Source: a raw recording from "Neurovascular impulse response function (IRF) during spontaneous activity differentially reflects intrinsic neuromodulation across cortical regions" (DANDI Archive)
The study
The authors image the dorsal cortex of awake, head-fixed mice through a wide-field microscope and ask whether the link between spontaneous neuronal activity and blood signals depends on neuromodulation and arousal, and how it differs across cortical regions.

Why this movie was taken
It is one of many resting-state recordings, not chosen for its content, so it may be uneventful. Female Thy1-jRGECO1a mouse, 124 days old, with a GRAB-NE sensor; no stimulus. Four simultaneous panels show one hemisphere (front up, midline left), brighter meaning more: neuronal calcium, norepinephrine, total hemoglobin change (blood volume), deoxyhemoglobin change. Contrast is fixed per panel; grey is change from baseline, not anatomy. Imaged at 10 Hz, three frames averaged: 188 frames, 0.3 s apart, 0–56.1 s; scale not recorded. Pupil (run median 0.27 of eye diameter) averages 0.38–0.45 in the first 4.5 s, peaks again at 0.43 around 20–22 s, and is 0.22–0.29 after about 25 s. Whisking stays low (at most 0.17 of run maximum in 2.2 s means). Single cells are not resolved. Vessel outlines or dimming in panels 1–2 can be artefacts; motion and bleaching were not further corrected.

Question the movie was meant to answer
How do calcium, norepinephrine and hemoglobin signals vary over time and across the cortex, and how do they relate to each other and to pupil size?

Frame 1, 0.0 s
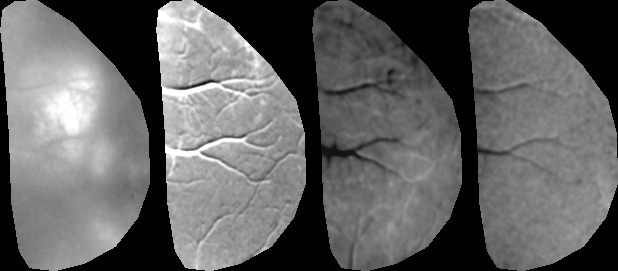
The dorsal cortex of this awake mouse couples three systems: pyramidal neurons, whose pooled activity Thy1-jRGECO1a reports as calcium; locus coeruleus axons, whose norepinephrine release GRAB-NE senses; and the vessels that feed and drain the tissue. In other work, local firing dilates arterioles within a second or two, raising total hemoglobin and washing out deoxyhemoglobin, while norepinephrine can constrict vessels. The recording asks how far spontaneous blood signals follow local neurons and how far they follow brain-wide arousal.

The mouse starts aroused, with a wide pupil and norepinephrine above baseline across nearly the whole hemisphere; the sharp vessel outlines there are probably hemodynamic or motion residue rather than release. Neurons are active in patches: calcium is highest in a mid-anterior focus, probably sensorimotor cortex, with weaker foci behind and lateral to it and near the posterolateral edge. Blood volume does not mirror that map. It is low frontally and lowest in the large trunk reaching the midline, probably a vein, while thin lateral branches, perhaps arterial, are relatively higher. Deoxyhemoglobin is near uniform but reduced along the same trunks, consistent with less, or better oxygenated, venous blood. A single frame cannot show whether blood is lagging the neurons or being held down by norepinephrine.

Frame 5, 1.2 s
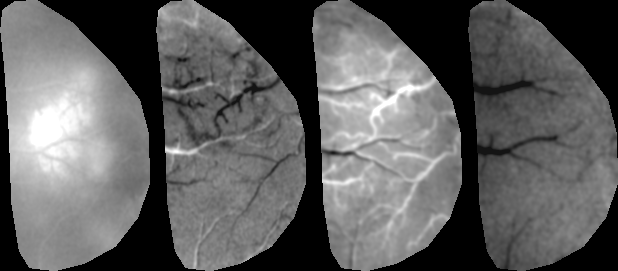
The cortex is now filling with blood as the GRAB-NE signal falls. Total hemoglobin rises within a second across the hemisphere, most steeply in branching vessels entering from the lateral edge, which supports their being arteries; the strongest branch runs toward the active mid-anterior cortex. In the trunks draining to the midline, deoxyhemoglobin falls while total hemoglobin recovers. This favors better-oxygenated venous blood over simply less blood, probably because inflow is outrunning oxygen use.

The neurons do not follow one steady course: the first calcium focus fades by 0.6 s, then a stronger one ignites more medially and posteriorly by 0.9 s. The arteries were already filling at 0.3 s, so this second burst cannot have started the dilation; earlier firing could have. Waning norepinephrine may also be releasing constriction, but the sensor gives little support for that: its drop is broad and mirrors the blood filling frame by frame, and its dark anterior branches match the filling arteries. At least half of it is probably hemoglobin absorption, which in other work can be as large as GRAB responses themselves (PMC12119086), and the pupil stays wide.

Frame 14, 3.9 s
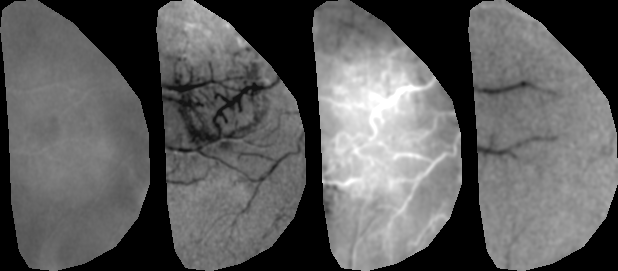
The neurons have fallen quiet while the blood response outlasts them. Pyramidal activity moves in short bursts: a posterior area, probably visual cortex, lights up at 1.5 s and the medial focus weakens by 1.8 s; the medial and mid-anterior patches re-ignite at 2.1-2.4 s; and the locally strongest burst, at 3.0 s, lies more anterior and lateral. By 3.9 s calcium is low across the hemisphere, so this is a widespread silence, perhaps a down-state-like lull, although the pupil is still wide on average.

Mid-cortical tissue, not just its arteries, is now engorged with blood around the recently active areas. It filled by 2.4 s, dipped abruptly at 2.7 s, then refilled by 3.9 s. The refilling is consistent with vessels following repeated firing with a lag, but the one-frame dip spans the whole hemisphere and is probably too fast for arteriolar tone, so a pressure or movement change is more likely there. Deoxyhemoglobin returns toward baseline in tissue and, more slowly, in the draining trunks, which stay well below the tissue, probably because the oxygen surplus is shrinking.

Frontally, GRAB-NE jumps at 2.7 s in the same frame as blood volume falls. Reduced hemoglobin absorption suits so exact a match better than release followed by constriction, and absorption probably also darkens the blood-filled mid-cortical patch.

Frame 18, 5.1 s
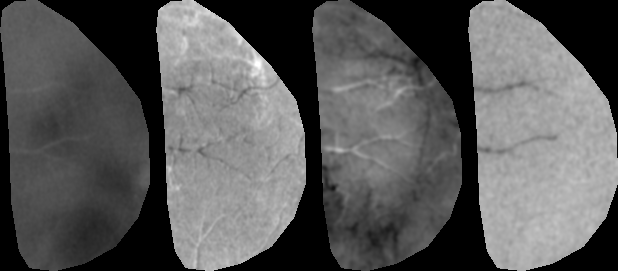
The blood response is now collapsing, and the cortex drains from its arteries toward its veins. The lateral arteries and mid-cortical tissue lose volume steadily from 4.2 s. By 4.8-5.1 s the forked trunks reaching the midline are among the fullest vessels, while deoxyhemoglobin in them stays below that of the surrounding tissue. They are probably veins still carrying off the oxygen-rich surplus. Tissue deoxyhemoglobin rises as inflow wanes, so oxygen use is probably catching up with supply.

The neurons had not reached their floor at 3.9 s: calcium sinks further, deepest in posterior cortex and a medial patch. Blood volume also becomes lowest posteriorly, consistent with lost neuronal drive.

GRAB-NE rises across the hemisphere, most strongly anterolaterally, so norepinephrine may be adding constriction. However, the dark mid-cortical patch clears as blood leaves, supporting hemoglobin absorption there, and the relief-like vessel edges at 4.8 s suggest motion. The sensor rise may therefore be only partly release.

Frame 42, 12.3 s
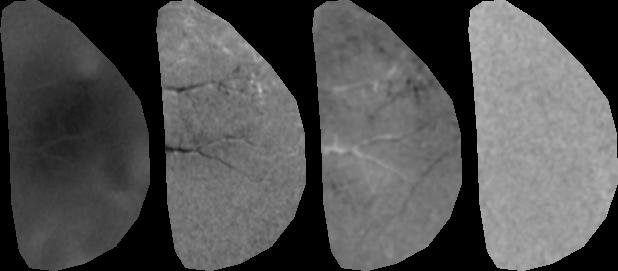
The cortex empties and refills more than once, and blood volume only partly follows its neurons. Blood volume bottoms at 5.7 s, partly recovers, then bottoms again at 7.8 s, when the lateral arteries and the tissue they feed are emptiest. A widespread calcium lull precedes this, so lost drive probably contributes; GRAB-NE is also high, but it is high exactly where and when blood is low, so noradrenergic constriction is less certain. Tissue deoxyhemoglobin peaks near 5.7 s and the midline trunks lose their deficit, strengthening their identity as veins: the oxygen surplus has drained, and extraction is probably catching up with weaker inflow.

At 7.5 s neurons fire frontally, anterolaterally and in a compact posterolateral focus, perhaps barrel or auditory cortex. By 8.1-8.7 s frontal blood volume rises, a delay suiting neurovascular coupling; the matching frontal GRAB-NE dip is probably mostly absorption. The posterolateral focus keeps recurring, at 9.6 and 11.1 s, without a distinct local blood patch.

The hemisphere then loses blood once more. Volume dips at 11.1-11.4 s, deoxyhemoglobin peaks at 11.7 s, most in the midline veins, and GRAB-NE rises and falls with the dip. By 12.3 s blood volume has recovered broadly, even where mid-cortical calcium is deeply low. A brief global fall in inflow fits this better than local firing, although a weak calcium rise at 11.4 s may assist the recovery.

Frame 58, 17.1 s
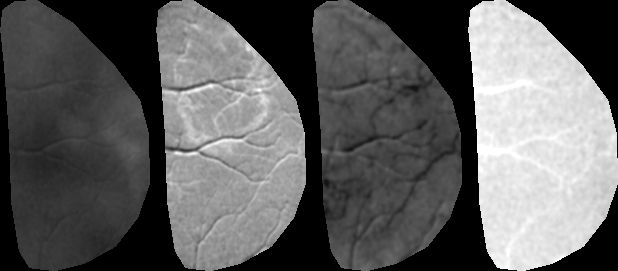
The whole hemisphere twice loses blood and turns deoxygenated, too broadly for local firing to explain. Between 12.3 and 13.2 s blood volume falls while deoxyhemoglobin rises almost uniformly, although calcium is high only in anterolateral and posterolateral foci. By 13.8 s volume is already recovering and neurons are quiet, yet the midline-draining veins now stand out most from the tissue in deoxyhemoglobin, probably as desaturated blood reaches them about half a second late. By 14.7 s those veins have dropped slightly below the tissue, and a weak calcium rise spreads over the anterior half of the hemisphere. In the second episode volume falls from 16.2 s and bottoms at 16.5 s, about as low as before, while deoxyhemoglobin climbs somewhat higher, to its peak at 17.1 s, with only weak lateral calcium activity.

A brief fall in inflow, from constriction or a blood-pressure or breathing change, could raise oxygen extraction in this way. GRAB-NE rises in both episodes, which fits noradrenergic constriction, but its bright branches trace emptied arteries and the rise is about what the lost blood would produce, so reduced hemoglobin absorption probably dominates. Paired vessel edges at 16.8-17.1 s suggest motion; it could distort the second episode, but explains the vein-delayed first one less well.

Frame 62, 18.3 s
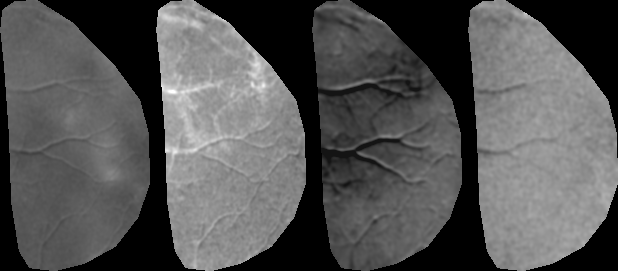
The cortex reoxygenates, then its midline veins suddenly lose blood as neurons become active more broadly. From 17.4 to 18.0 s blood volume partly recovers and deoxyhemoglobin falls, while the veins stay more deoxygenated than the tissue, supporting delayed drainage. Pyramidal activity is still local: posterolateral at 17.4 s, anterolateral at 18.0 s.

At 18.3 s calcium rises across the hemisphere, with mid-cortical and posterolateral foci. Within 0.3 s total hemoglobin plunges in the midline trunks and anteromedial cortex, and deoxyhemoglobin drops below tissue in those trunks. A joint fall suggests veins holding less blood, perhaps because a posture or breathing change altered venous pressure. This is probably too fast for neurovascular coupling, and motion could contribute: relief-like vessel edges appear at 17.7–18.0 s.

GRAB-NE rises anteromedially, shortly before the pupil peak at 20–22 s, which fits arousal. However, it is brightest over the emptied veins, so reduced absorption probably inflates it.

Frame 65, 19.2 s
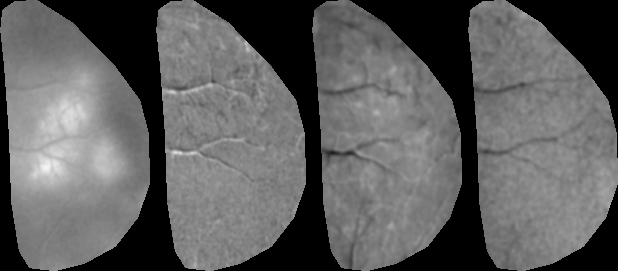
Pyramidal neurons now fire together in three mid-hemisphere territories, the strongest such burst since about 3 s. The mid-anterior and posterolateral foci strengthen by 18.6 s, and a posteromedial focus, faint at first, becomes the brightest by 19.2 s. Together they probably span limb and whisker somatosensory cortex, so a body movement could be driving them, although whisking stays low. Calcium grows smoothly in patches unlike the vessel pattern, which supports real firing.

GRAB-NE surges medially and anteriorly at 18.6 s, then falls most of the way back by 19.2 s. That is probably too quick for norepinephrine clearance and sensor unbinding alone. Strong paired vessel edges at 18.6-18.9 s indicate brain displacement, and blood volume rebounds within 0.3 s as GRAB-NE falls. Displacement therefore contributes to the venous emptying of 18.3-18.6 s. It does not explain all of it: sliding a vessel sideways gives paired edges that cancel across its width, and the loss of blood remains when the full width is counted. In other mice the large draining veins lose blood at the start of locomotion, before the arteries fill (PMC11931294), so a brief real emptying is likely.

By 19.2 s tissue and arterial blood volume edge up and deoxyhemoglobin falls, perhaps the onset of dilation by this burst, but deoxyhemoglobin is still flickering between frames.

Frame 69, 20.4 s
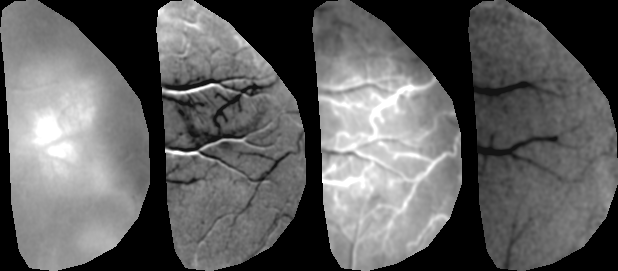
The cortex is mounting a blood response as large as the one at the start, about a second after the neuronal burst began. Lateral arteries fill visibly from 19.2-19.5 s and widen steadily, as does a medial-edge vessel that is probably an artery too. By 20.4 s the surrounding tissue is engorged, strengthening the dilation onset suspected at 19.2 s. Filling extends beyond the calcium foci, so conducted dilation or arousal probably adds to local coupling.

Deoxyhemoglobin falls across the hemisphere, most deeply in the midline veins. Their early drop coincided with low blood volume and paired edges, so displacement could contribute; by 20.4 s volume has recovered while deoxyhemoglobin remains far below baseline, supporting oxygen-rich outflow.

Pyramidal firing peaks mid-anteriorly at 19.5-19.8 s, ebbs at 20.1 s, then reignites in two medial foci too late to have caused the dilation.

GRAB-NE rises frontally by more than 1% while frontal blood volume hardly changes, so absorption alone explains it poorly; with the pupil now wide, norepinephrine release is likely, and it may be what keeps frontal vessels from filling. Its dark mid-cortical arteries are probably absorption.

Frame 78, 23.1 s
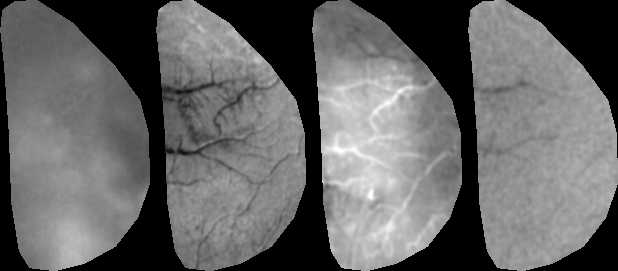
The cortex's oxygen surplus is draining away while its neuronal drive moves backward. Blood volume in the mid-cortical arteries and tissue peaks around 21.3 s, then eases. The midline veins remain strongly depleted of deoxyhemoglobin until 22.5 s, then lose about half of that deficit by 23.1 s. Because these trunks are still at their fullest at that point, oxygenation is probably normalizing before volume, as after the first response. The deeper medial deoxyhemoglobin drop at 20.7-21.0 s is brief and coincides with paired vessel edges, so it may be partly motion.

Mid-cortical firing subsides as posterolateral neurons ignite at 21.0 s, and by 22.2 s activity spans posterior, probably visual, cortex. Blood volume there is still low at 22.2 s but has risen about 2 µM by 23.1 s, when the calcium has halved. This delay and matching territory fit local neurovascular coupling. Lateral cortex instead loses volume where calcium is low.

Frontal GRAB-NE stays raised, swinging between about 0.6 and 2.2% as frontal blood volume swings the opposite way. Absorption probably drives the swings, but the raised level itself coincides with the pupil's second peak and supports sustained noradrenergic arousal.

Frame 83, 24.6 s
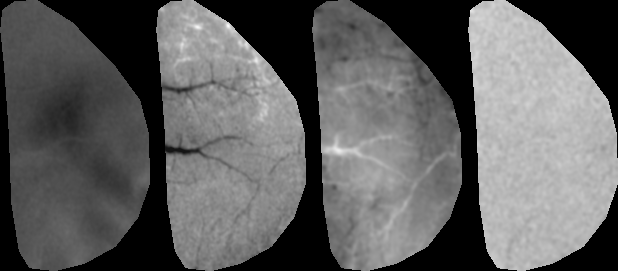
The cortex falls silent and its blood response collapses, arteries first. Calcium sinks across the hemisphere after 22.5 s and passes below baseline by 24.0 s, deepest in the mid-anterior territory that fired hard at 19.5-19.8 s and in a posterolateral band. A dip deepest in a recently active area suggests a down-state-like rebound. Absorption is a poor explanation, because calcium keeps falling as hemoglobin leaves.

The mid-anterior arteries narrow steadily from 23.1 s, whereas tissue blood volume holds until 24.0 s and only then drops steeply. The more posterior midline trunk stays fullest, consistent with a vein draining last. The lag suits lost neuronal drive, although constriction or a pressure change could speed the fall. Deoxyhemoglobin was already rising before this, and the veins' deficit is gone by 24.0-24.6 s, so oxygenation again normalizes before volume.

GRAB-NE rises as blood leaves, its bright anterior branches matching emptied vessels, while the pupil is heading toward its smaller size after 25 s. Much of this rise is therefore probably reduced absorption, though some release and constriction remain possible.

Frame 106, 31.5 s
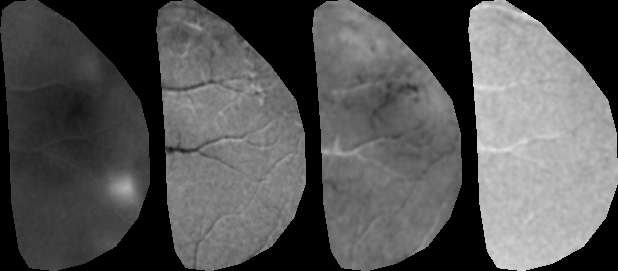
The cortex overshoots from surplus into undershoot: its arteries empty and its veins now carry blood more deoxygenated than the tissue. By 25.8 s blood volume has collapsed across the hemisphere, including the lateral artery that was still full at 24.6 s. Deoxyhemoglobin stands out in the midline veins, most strongly at 26-27 s. With neurons largely quiet, weaker inflow explains this better than greater oxygen use.

Recovery follows local firing only in part. By 27.6 s blood volume is back near baseline almost everywhere, including posterior cortex that is silent, so a global return of inflow leads. Frontal calcium rises by 27.0-28.2 s and lateral calcium by 28.2-30.3 s, and both territories then fill above baseline by 30.3-31.5 s. Mid-anterior arteries stay depleted where calcium remains lowest, which supports neurovascular coupling. Deoxyhemoglobin rises once more, hemisphere-wide, at 29.1-30.0 s. The vessel edges at 29.1 s are probably motion.

GRAB-NE is high through the emptied phase and then falls as blood returns, while the pupil stays small. Norepinephrine may contribute, but absorption probably makes up most of the change.

At 31.5 s the posterolateral focus seen earlier fires intensely, still without a local blood patch, while the veins remain slightly more deoxygenated than the tissue.

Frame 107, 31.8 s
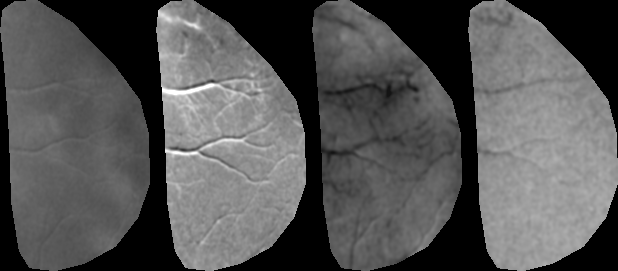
The cortex switches within 0.3 s from one intense posterolateral focus to weak, widespread activity, a shift that probably accompanies a small body or head movement. The focus nearly vanishes while calcium rises over medial, mid-anterior and posterior cortex, including the territory that was deeply quiet. The change is smooth and regional, with lateral cortex staying lower, so some real recruitment of pyramidal neurons is likely. The focus fades very quickly, but jRGECO1a could follow a brief burst ending.

Blood volume drops across the hemisphere and deoxyhemoglobin falls with it, and the midline veins flip from more to less deoxygenated than the tissue. Local oxygen exchange could hardly reverse that in one frame. Strong paired vessel edges in GRAB-NE show displacement, as at 18.6 s, but the veins lose signal across their full width, which sideways displacement alone would not produce. A brief fall in venous volume, perhaps squeezed out by a pressure change, would lower total and deoxyhemoglobin together; draining veins behave this way at locomotion onset in other mice (PMC11931294). The GRAB-NE rise, brightest along the anterior trunk, is not reliable evidence of release.

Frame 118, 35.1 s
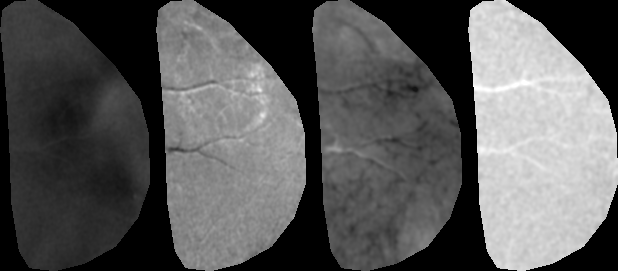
The cortex runs a complete burst, blood response and oxygen undershoot in about three seconds. The weak activity at 31.8 s grows into a moderate mid-anterior and mid-cortical burst at 32.4 s, then reaches posterior and posterolateral cortex by 33.0 s, supporting real recruitment rather than motion alone. At about 4% its mid-anterior calcium is well under half that of the bursts at 3 and 19.5 s. Mid-cortical arteries begin refilling at 32.4 s, rise above baseline by 33.0 s and peak around 33.6 s, when most neurons are already silent. The lag fits neurovascular coupling, and the response is smaller and much shorter than the one at 20-24 s, when the pupil was wider.

The deepest calcium lows again include recently active mid-anterior cortex, so a down-state remains plausible. The compact posterolateral focus fires alone at 33.9 s, still without a local blood patch.

Blood volume collapses by 34.5 s, sparing the more posterior midline trunk and part of posterolateral cortex. Tissue deoxyhemoglobin rises first; the veins flip from below tissue to above it by 34.8-35.1 s, consistent with delayed drainage. Anterolateral GRAB-NE brightens along emptied vessels, so absorption probably contributes.

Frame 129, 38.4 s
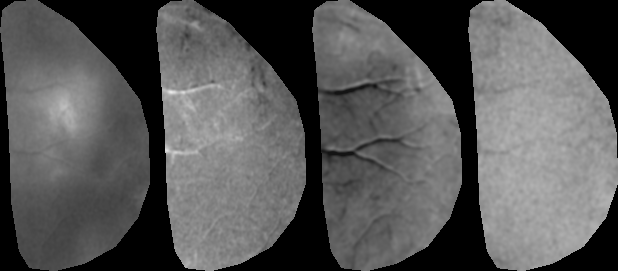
The cortex comes out of its oxygen undershoot, then breaks its mid-cortical silence with an abrupt burst. Until 36.6 s the anterolateral arteries stay depleted, emptiest at 36.0-36.3 s, and the veins remain more deoxygenated than the tissue. Because that venous signal lasts about three seconds, real desaturation is likely. GRAB-NE is brightest exactly over the emptied arteries and fades as they refill, so absorption probably exaggerates any release.

Reoxygenation comes in two steps. Deoxyhemoglobin drifts down by about 0.6 µM between 36.3 and 37.2 s, while mid-cortical neurons are still silent, then stays level until the burst. Brief firing at the edges, anterolateral at 36.3 s, then lateral and frontal, could have started this, and frontal blood volume does rise by 37.8 s. The arteries are refilling by then too. The larger fall, over 1 µM, comes only at 38.4 s with the burst itself.

Calcium begins rising hemisphere-wide at 38.1 s, and by 38.4 s mid-anterior neurons fire strongly. Blood volume drops in the midline trunks, as at 18.3 and 31.8 s, again across the full width of the vessels. This third coincidence links widespread recruitment to sudden venous emptying, perhaps through a small movement and pressure change; the arteries have not yet filled above baseline.

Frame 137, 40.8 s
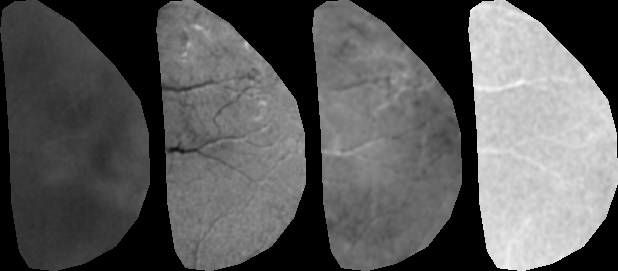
The burst now draws blood to the neurons that fired. Mid-anterior firing continues at 38.7 s, then spreads posteromedially and faintly posterolaterally by 39.3 s. From 39.0 s the lateral artery and its mid-anterior branches have filled, about a second after the burst began, and they stay full through 39.6 s as those neurons fall silent. Frontal and posterior cortex gain less blood and only briefly, at 39.0 s, so this is the clearest local neurovascular coupling so far. The veins flanking this territory lose deoxyhemoglobin until 39.9 s, while the posterior trunk's posterolateral branch barely does, suggesting oxygen surplus from the activated tissue.

The response then collapses. By 40.5 s deoxyhemoglobin is high across the whole hemisphere, and by 40.8 s the veins exceed the tissue, consistent with delayed drainage. Blood volume is already back above baseline by then, so the loss lasted only about half a second. A reach beyond the active territory suggests a brief global fall in inflow, from constriction or blood pressure, as at 13 and 17 s. GRAB-NE darkens along filled arteries, then along veins, so absorption probably dominates it; paired edges also show motion.

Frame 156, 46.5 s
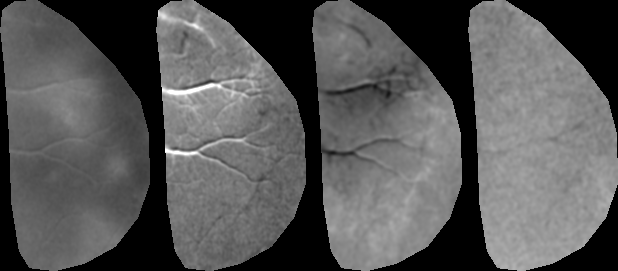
The cortex has spent about five seconds in its most sustained deoxygenation of the movie, ended by another abrupt hemisphere-wide awakening. From 40.5 to 45.9 s deoxyhemoglobin stays high nearly everywhere and peaks at 43.8-44.7 s, with the midline veins far above the tissue at near-baseline blood volume while the mid-anterior arteries empty. The neurons beneath those arteries fall into their deepest silence, apart from brief posterolateral firing, so greater oxygen use is unlikely. Lost local drive fits the arterial emptying, but the global reach suggests slower inflow or a breathing change.

GRAB-NE sinks across the hemisphere to its lowest sustained level by 44-45 s, when the pupil is smallest. Blood volume rises too little to explain so large a fall by absorption, so noradrenergic tone has probably ebbed with arousal, and constriction by norepinephrine is an unlikely cause of the low inflow.

Deoxyhemoglobin eases by 45.3 s while lateral neurons become active, but climbs back slightly by 45.9 s. The decisive reoxygenation comes with the awakening: at 46.2 s calcium rises across the hemisphere, deoxyhemoglobin falls about 1.5 µM and the veins lose blood in a single frame, and by 46.5 s the mid-anterior patch leads. The brightened GRAB-NE trunks probably reflect that lost venous absorption and movement, as in the earlier bursts.

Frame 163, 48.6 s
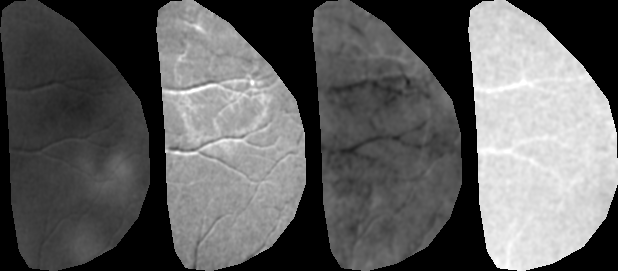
The cortex turns a brief burst into an equally brief blood response, then swings into deep, hemisphere-wide undershoot. Most firing is gone by 46.8 s, just as the oblique lateral artery and posterior cortex fill. The artery was already faintly full at 46.5 s, so earlier lateral firing or a systemic change probably helped start this. Filling is strongest posteriorly although the burst was strongest mid-anteriorly, so local coupling is looser than at 39 s.

The midline veins lose deoxyhemoglobin until 47.4 s, after arterial filling has begun to ease. Blood volume then collapses everywhere, bottoming at 48.3 s, tissue deoxyhemoglobin climbs, and only by 48.6 s do the veins exceed it, again consistent with delayed drainage. The oblique artery never stands out in deoxyhemoglobin, supporting its identity.

This reach, with mid-anterior neurons silent at 48.0 s, suggests globally reduced inflow. Norepinephrine may contribute, because GRAB-NE rises broadly. However, the same mid-cortical arterial ring flips from dark to bright as blood leaves, so absorption is substantial. Posterolateral neurons ignite at 48.3 s and calcium lifts weakly elsewhere; by 48.6 s blood volume has regained about half of its loss in every region, too broadly for that one focus to explain.

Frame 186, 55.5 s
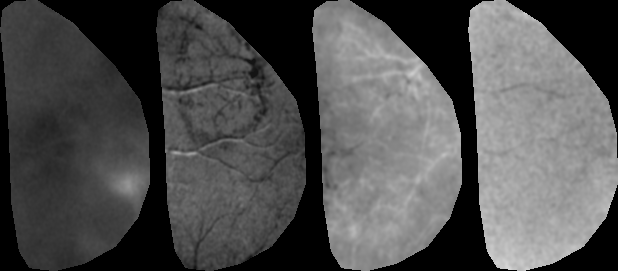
The cortex's blood supply now swings repeatedly across the whole hemisphere, about every two to three seconds, while its neurons stay mostly quiet. Blood volume peaks at 49.2-49.5 s, collapses at 50.7-51.0 s, recovers above baseline by 51.9 s, dips at 52.5 s, collapses again by 54.6 s, then rebounds by 55.2-55.5 s. Deoxyhemoglobin moves oppositely, with the midline veins above tissue at 51.0 s and below it at 52.2 s, so inflow is probably fluctuating. The anterolateral arterial tree empties most and by 55.5 s is among the fullest vessels, suggesting changing arterial tone; blood pressure could contribute.

The quiet breaks once. At 52.2 s calcium rises by about 2% over the whole hemisphere and fades by 53.4 s, with a lateral mid-cortical focus at 52.5-52.8 s. Blood volume drops in tissue and veins in the same frame, as in earlier recruitments, although the veins stand out less, and little arterial filling follows. Paired edges mark motion at 49.8-52.2 s, but are weak at 54.3 s.

Weak lateral and frontal firing at 54.3 s may assist the last rebound. The posterolateral neurons fire strongly at 55.5 s as the nearby oblique artery fills, but filling is far broader than their focus and includes quiet medial cortex.

GRAB-NE inverts with volume, its arterial ring flipping from brightest to darkest with a small pupil. Absorption probably dominates, although noradrenergic constriction remains possible.

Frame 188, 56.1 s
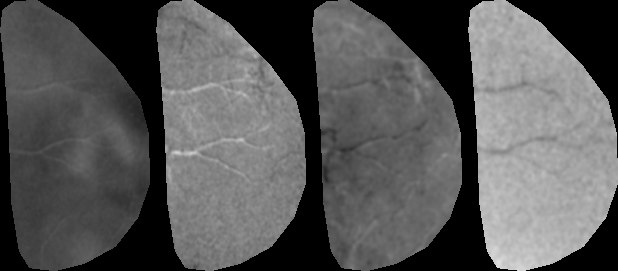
The cortex loses blood again as its posterolateral neurons fall silent, ending the movie mid-swing. That focus still fires strongly at 55.8 s, while anterolateral calcium sinks, but is gone by 56.1 s, when calcium rises weakly across the hemisphere, most in mid-cortical and lateral territories. The same handover occurred at 31.5-31.8 s, but other posterolateral bursts, as at 33.9 and 43.5 s, led to nothing, so the sequence may be chance.

The midline veins lose deoxyhemoglobin by 55.8 s, which fits oxygen-rich outflow from the preceding filling. By 56.1 s blood volume has fallen hemisphere-wide by about 1.4 µM from its 55.5 s peak. The anterolateral and oblique arteries lose about 2 µM, more than the midline veins, while tissue deoxyhemoglobin climbs, so inflow is probably weakening through arterial constriction or lower pressure. This differs from 18.3, 31.8, 38.4 and 46.2-46.5 s, when the veins emptied first and deoxyhemoglobin fell.

GRAB-NE brightens broadly and its dark arterial ring disappears as blood leaves. Its venous trunks shine in the calcium signal too, so lost absorption contributes; arousal-linked release remains possible but unproven.

